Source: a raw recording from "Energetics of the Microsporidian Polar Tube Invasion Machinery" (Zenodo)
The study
The authors film live spores of the microsporidian Anncaliia algerae in a polar tube firing (germination) assay, in media thickened with 0, 0.5, 1, 2, 3 or 4% methylcellulose. Methylcellulose raises the viscosity of the surrounding medium; 0% is the control.

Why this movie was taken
It is one recording of many, spore 1 of the 4% condition, the most viscous used. The collection lets individual spores be compared across viscosities. It is a single greyscale panel of high-speed transmitted light (exact contrast method uncertain), with no fluorescent marker; brightness reflects refraction and focus. There are 201 frames, 7.59 ms apart (about 132 per second), 0 to 1.52 s; even spacing is assumed, as some file timestamps are irregular. The field is 37.0 by 55.2 µm, at 0.1524 µm per pixel. Time 0 is only the clip start; the germination trigger, its timing and the temperature are unknown. The authors cropped the clip in space and time around one spore, and other spores may be in view. Light smoothing and a fixed contrast curve that boosts faint detail were applied. Anything out of the focal plane may look faint or blurred.

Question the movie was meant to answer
How does polar tube firing proceed over time in a highly viscous medium, and does it differ from that in less viscous media?

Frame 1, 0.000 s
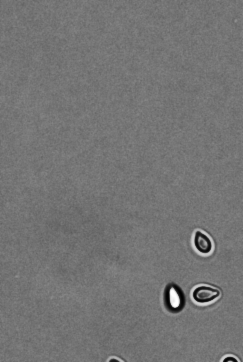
The main spore, an *Anncaliia algerae* cell, is still loaded and has not visibly fired: its interior is highly refractile, as expected of a spore packed with dense contents, and no tube leaves its narrow end, which should be the apical pole.

In microsporidia generally, a stiff chitin and protein wall encloses the infectious sporoplasm with its nuclei, a polar tube coiled beneath the wall and anchored at the apex, and a posterior vacuole at the blunt end. Once triggered, the spore is thought to build up internal pressure, probably osmotically, until the apex gives way. The tube then shoots out, probably by turning inside out, reaches many times the spore's length in about a second, and carries the sporoplasm through a bore far narrower than the cell. None of these internal parts can be resolved here.

The 4% methylcellulose raises the resistance of the surrounding fluid, so the firing will test whether external drag limits tube speed or length, or whether dissipation inside the spore and tube matters more.

The neighbouring spores have duller, greyer cores, so they may already have discharged, although a different focal depth could give the same look. Because the trigger time is unknown, pressure may already be building unseen in the main spore.

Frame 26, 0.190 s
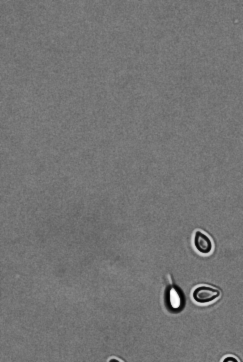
The main spore has begun to fire: its apex has opened and the polar tube is emerging from the narrow end, confirming that this is the apical pole and that the spore was still loaded. The apex looks closed through 0.091 s, a small nub appears by 0.129 s, and by 0.190 s a short, straight tube projects about 1.5 to 2 µm. That is roughly 20 µm/s, slow compared with the hundreds of µm/s reported for this species at peak, although any part tilted out of focus would be missed.

Internal pressure is probably driving the first stretch of tube out by eversion. The slow start could reflect resistance at the newly opened apex, pressure still rising, or drag from the methylcellulose; one spore cannot separate these.

The spore body remains highly refractile and keeps its shape, so there is no visible sign yet that much of its contents has left. The neighbours show no change.

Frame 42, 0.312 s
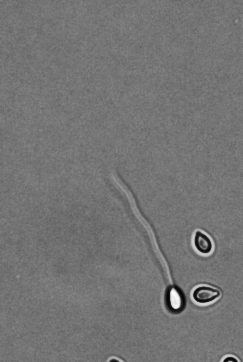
The spore has moved from its slow start into rapid firing, and the polar tube has grown from about 2 to 20 µm, several times the spore's length. Extension quickens from roughly 90 µm/s at first to about 200 µm/s near the end, now within the range reported for this species (up to 300 µm/s) [PMC10468886].

The tube follows a gently wavy path, and bends already laid down stay nearly in place while new length appears beyond them. This supports eversion at the tip: a tube pushed out whole from its base would carry its bends forward. Because the everted shaft hardly moves, drag from the methylcellulose probably acts mainly near the advancing tip. The tube speeds up in the same medium, so external viscosity alone does not explain the slow start; rising pressure or easing resistance at the apex is more likely.

The spore recoils backward by about 0.1 µm while its neighbours stay put, so the advancing tube is probably pushing on its anchor. Its core is still highly refractile but broadens and dims very slightly from about 0.26 s. That may be the first shift of contents as tube leaves, or a slight tilt. Sporoplasm transfer is not visible.

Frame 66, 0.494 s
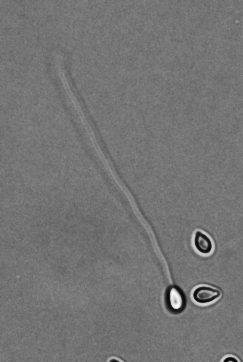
The polar tube everts at its fastest so far, then its visible extension slows sharply. It adds about 14 µm between 0.312 and 0.372 s, roughly 240 µm/s, and reaches about 34 µm. By 0.403 s it is near 37 µm, and beyond that only a faint, blurred end creeps on by about 3 µm. The tube may be continuing out of the focal plane; the slowdown could also mean that eversion is ending or that driving pressure has fallen. The peak speed shows that 4% methylcellulose does not prevent rapid firing.

The spore responds mechanically to the change of pace: it springs forward by about 0.1 µm between about 0.34 and 0.43 s, undoing the recoil of the fast phase, then slides back again by 0.494 s. The push of the tube on its anchor probably drops as fast eversion ends and then returns. The older bends stay nearly in place.

The spore also shows its first clear internal change. A grey spot emerges near its rear end at about 0.33 to 0.37 s, while the tube is still lengthening at full speed, and strengthens through 0.494 s. This timing fits contents rearranging as coiled tube leaves, perhaps with posterior vacuole expansion. Most of the interior remains refractile, and no sporoplasm is seen emerging.

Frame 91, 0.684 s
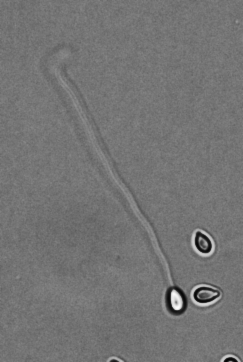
The polar tube has almost stopped lengthening in the focal plane, and its leading part now bends and leaves focus. The blurred end creeps forward until about 0.56 s, stops, and from about 0.65 s swings to one side, forming a broad hook. This favours the earlier out-of-focus explanation over a simple complete stop, but the end may equally be curling as eversion finishes: a J-shaped hook is known at the tip of extruded *A. algerae* tubes [PMC10468886]. Extruded microsporidian tubes generally measure 50 to 500 µm [PMC10468886], so roughly 37 µm in focus need not be the final length. The true speed can no longer be read.

The spore body slides backward by about 0.2 µm, away from its tube, while its neighbours stay in place. The tube is probably pushing back on it as the distal part meets resistance from the methylcellulose or a surface.

The grey spot in the rear half darkens and sharpens slightly, consistent with continuing internal rearrangement. The rest of the interior remains refractile, with no abrupt change and no sporoplasm at the visible end of the tube, so bulk cargo delivery has probably not happened yet.

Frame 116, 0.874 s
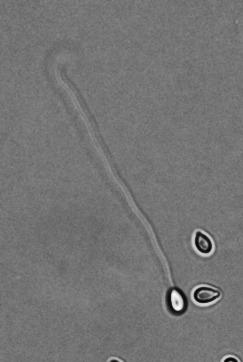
The firing has entered a slower phase in the focal plane. The spore adds no measurable in-focus tube, while the distal few micrometres bend more steeply and the hooked blur beyond them fades and spreads. The distal tube is therefore probably moving further from the focal plane, which fits continued eversion out of view. A finished tube that is merely drifting, curling or relaxing would look similar, so neither final length nor the end of eversion can be read.

The shaft nearly keeps its path, and the spore creeps back by only about another 0.1 µm. This is small but in the same direction as before, so the tube may still be pushing weakly against its base.

Inside the spore, the grey spot darkens, broadens and lengthens slightly, suggesting that contents are still rearranging, perhaps around an expanding posterior vacuole. No sporoplasm is visible at the end of the tube and the body shows no sudden change, so bulk cargo delivery has probably not occurred, although much of the visible tube has been out for about half a second. The refractile look alone is weak evidence, because the rigid wall can keep a spore bright around a grey centre after its contents leave, and early cargo could already be in the tube.

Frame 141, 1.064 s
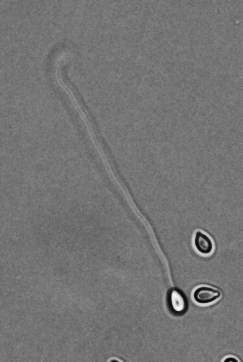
The main spore's polar tube adds no measurable in-focus length, but the system is not quite at rest. The spore shifts by only about 0.1 µm, mainly backward with a smaller sideways part, and turns slightly as its rear end moves more than its apex, while the neighbours nearly stay in place. The tube's bends near the spore become slightly more pronounced. Together these suggest weak compression along the tube, as if its far part meets resistance, but elastic relaxation of a finished tube could look similar.

The hooked blur at the distal end becomes somewhat clearer instead of continuing to fade. This weakens the earlier reading of steady movement away from focus: the distal tube is probably being repositioned, and continued eversion remains unproven.

The grey spot in the spore's rear half darkens slightly and moves with the body, so contents may still be rearranging slowly. The rim of the interior stays highly refractile, and no sporoplasm is visible in the tube or at its visible end, so bulk cargo delivery has probably not happened yet.

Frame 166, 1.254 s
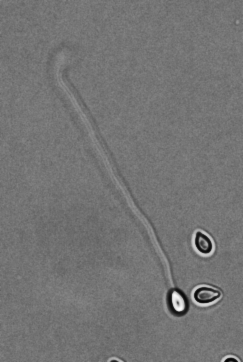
The main spore remains in its slow phase: its polar tube gains no measurable in-focus length, and no cargo emerges at its visible end. In *A. algerae* and its relatives, firing normally includes a static phase, when tube length is constant before cargo emerges at the far end [PMC10381864], so this pause need not mean failure. The spore drifts by about another 0.1 µm, mostly backward with a smaller sideways component, while its neighbours stay in place. The movement is therefore local, probably from weak forces passed along the tube to its anchored base. Continued tube extension out of focus or elastic relaxation in the viscous medium could both supply such forces.

The distal hook softens slightly and its curl opens, while the shaft behind it nearly keeps its path. The far part is therefore still shifting in depth or shape, with no steady advance.

The grey spot moves with the spore and goes on darkening at about the same slow pace as before, so internal rearrangement is continuing. About 0.85 s after in-focus extension slowed, the spore shows no sudden emptying and no sporoplasm is visible in the tube. A normal static phase, a delay and a stalled firing all remain possible.

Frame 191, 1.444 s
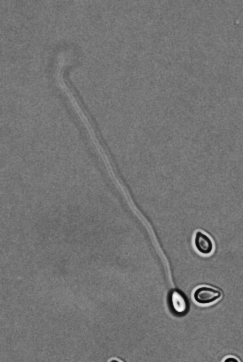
The main spore is still in its slow phase, with no cargo emerging in view and a polar tube that gains no measurable in-focus length. The spore moves by another 0.1 µm or less, mainly backward relative to its neighbours, which also drift slightly. The tube a few micrometres from the apex stays nearly in place while its base follows the spore, so the bend there sharpens slightly. This fits weak compression along the tube, though elastic relaxation remains possible.

The distal hook does not advance; it loses a little contrast and keeps its opened curve. The far tube is probably still settling slightly in depth or shape, with no evidence of steady eversion.

The grey spot inside the spore looks slightly darker and broader, so slow rearrangement is probably continuing. More than a second after the visible tube emerged, no sporoplasm is seen in it or at its visible end. In this spore, rapid tube firing is thus separated in time from any bulk delivery of cargo. Because a static phase before cargo release is a normal part of firing [PMC10381864], that interval cannot be credited to methylcellulose from one spore.

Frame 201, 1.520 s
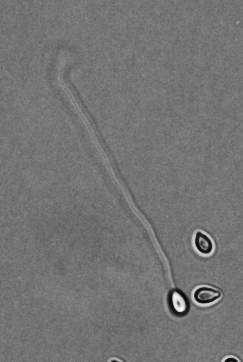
The main spore shows no new step in firing before the clip ends: the polar tube gains no in-focus length, the spore makes no measurable movement relative to its neighbours, and the grey spot in its rear half is unchanged. The distal hook also holds its shape, so the firing apparatus is close to rest over this short stretch.

In this spore, 4% methylcellulose allowed extension at about 240 µm/s, followed by an in-focus arrest near 37 µm lasting over a second. Full firing out of focus, a normal static phase before cargo release, and an incomplete, stalled firing all remain possible. No sporoplasm appeared at the visible tube end and the body never changed abruptly, so bulk delivery was not seen and probably had not happened. Whether viscosity matters needs the other spores.

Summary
A microsporidian spore infects by firing a coiled polar tube through its apex, probably by pressure-driven eversion, and then sending its sporoplasm through that tube. Neither pressure nor sporoplasm can be resolved here.

The *Anncaliia algerae* spore was loaded and closed until about 0.09 s. Its apex released a short tube by 0.129 s, which projected about 2 µm at 0.190 s. Extension then accelerated, reaching about 20 µm at 0.312 s and about 240 µm/s between then and 0.372 s. Older bends stayed nearly in place while new tube appeared beyond them, which supports eversion at the tip. During this burst the spore recoiled about 0.1 µm, and a grey spot began to form in its rear. By 0.403 s about 37 µm was in focus, visible extension almost stopped, and the spore sprang briefly forward.

A blurred end crept a few micrometres further to about 0.56 s, then bent into a hook that first curled and later opened slightly. The grey spot slowly darkened, and the body crept mainly backward. No sporoplasm transfer was visible. The tube may have continued out of focus, entered its normal static phase, or stalled.

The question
This movie answers the question partly. In 4% methylcellulose this spore fired in three phases: slow emergence (about 0.13–0.19 s), rapid extension (0.19–0.40 s) and an in-focus plateau lasting over a second (to 1.52 s). The frames from 0.190 to 0.403 s show that a highly viscous medium still permits hundreds of µm/s, within the range reported for this species (up to 300 µm/s) [PMC10468886]. Frames from 0.494 s onward cannot give final length, total firing time or cargo timing, because the distal tube is blurred and no cargo emerges in view.

The plateau is not by itself a sign of viscosity: firing normally includes a static phase before cargo emerges [PMC10381864]. Single spores from the same collection in 0% and 0.5% methylcellulose also pause, for very roughly 1 s and 0.5 s, before a cargo-like body appears at the tube end; another in 4% pauses for over a second. The movie alone cannot show whether firing differs in thinner media. That needs many spores across viscosities.

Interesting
1. No cargo appears for over a second after most of the visible tube is out. This may be the normal static phase, a lengthened one, or a stall. I am confident bulk delivery was not seen, but unsure of the reason. The bright body is weak evidence of a full spore, since spores in thinner media keep a bright rim after cargo seems to leave, and in this species transfer into the tube is reported to begin when only half of it is out [PMC10229552]. Longer recordings with labelled nuclei, at several viscosities, would separate these.

2. A grey spot appears in the spore's rear at about 0.33 to 0.37 s, while the tube is still at full speed, and darkens for most of the clip. It could be an expanding posterior vacuole or space left by the uncoiling tube. The spot is clear, and similar ones form in firing spores in other media, but its identity is a guess, and body tilt could contribute. Vacuole or membrane dyes with fast three-dimensional imaging would test this.

3. The spore moves about 0.7 µm relative to its neighbours, mainly backward, and turns by several degrees, mostly after visible extension slows. A small recoil and forward spring accompany the end of rapid firing. The tube may be pushing back on its anchor, through continued eversion or elastic relaxation. The movement is clear, but its cause is uncertain. Imaging the whole tube in depth, with tracer beads to exclude local flow, or cutting the tube with a laser, would test this.

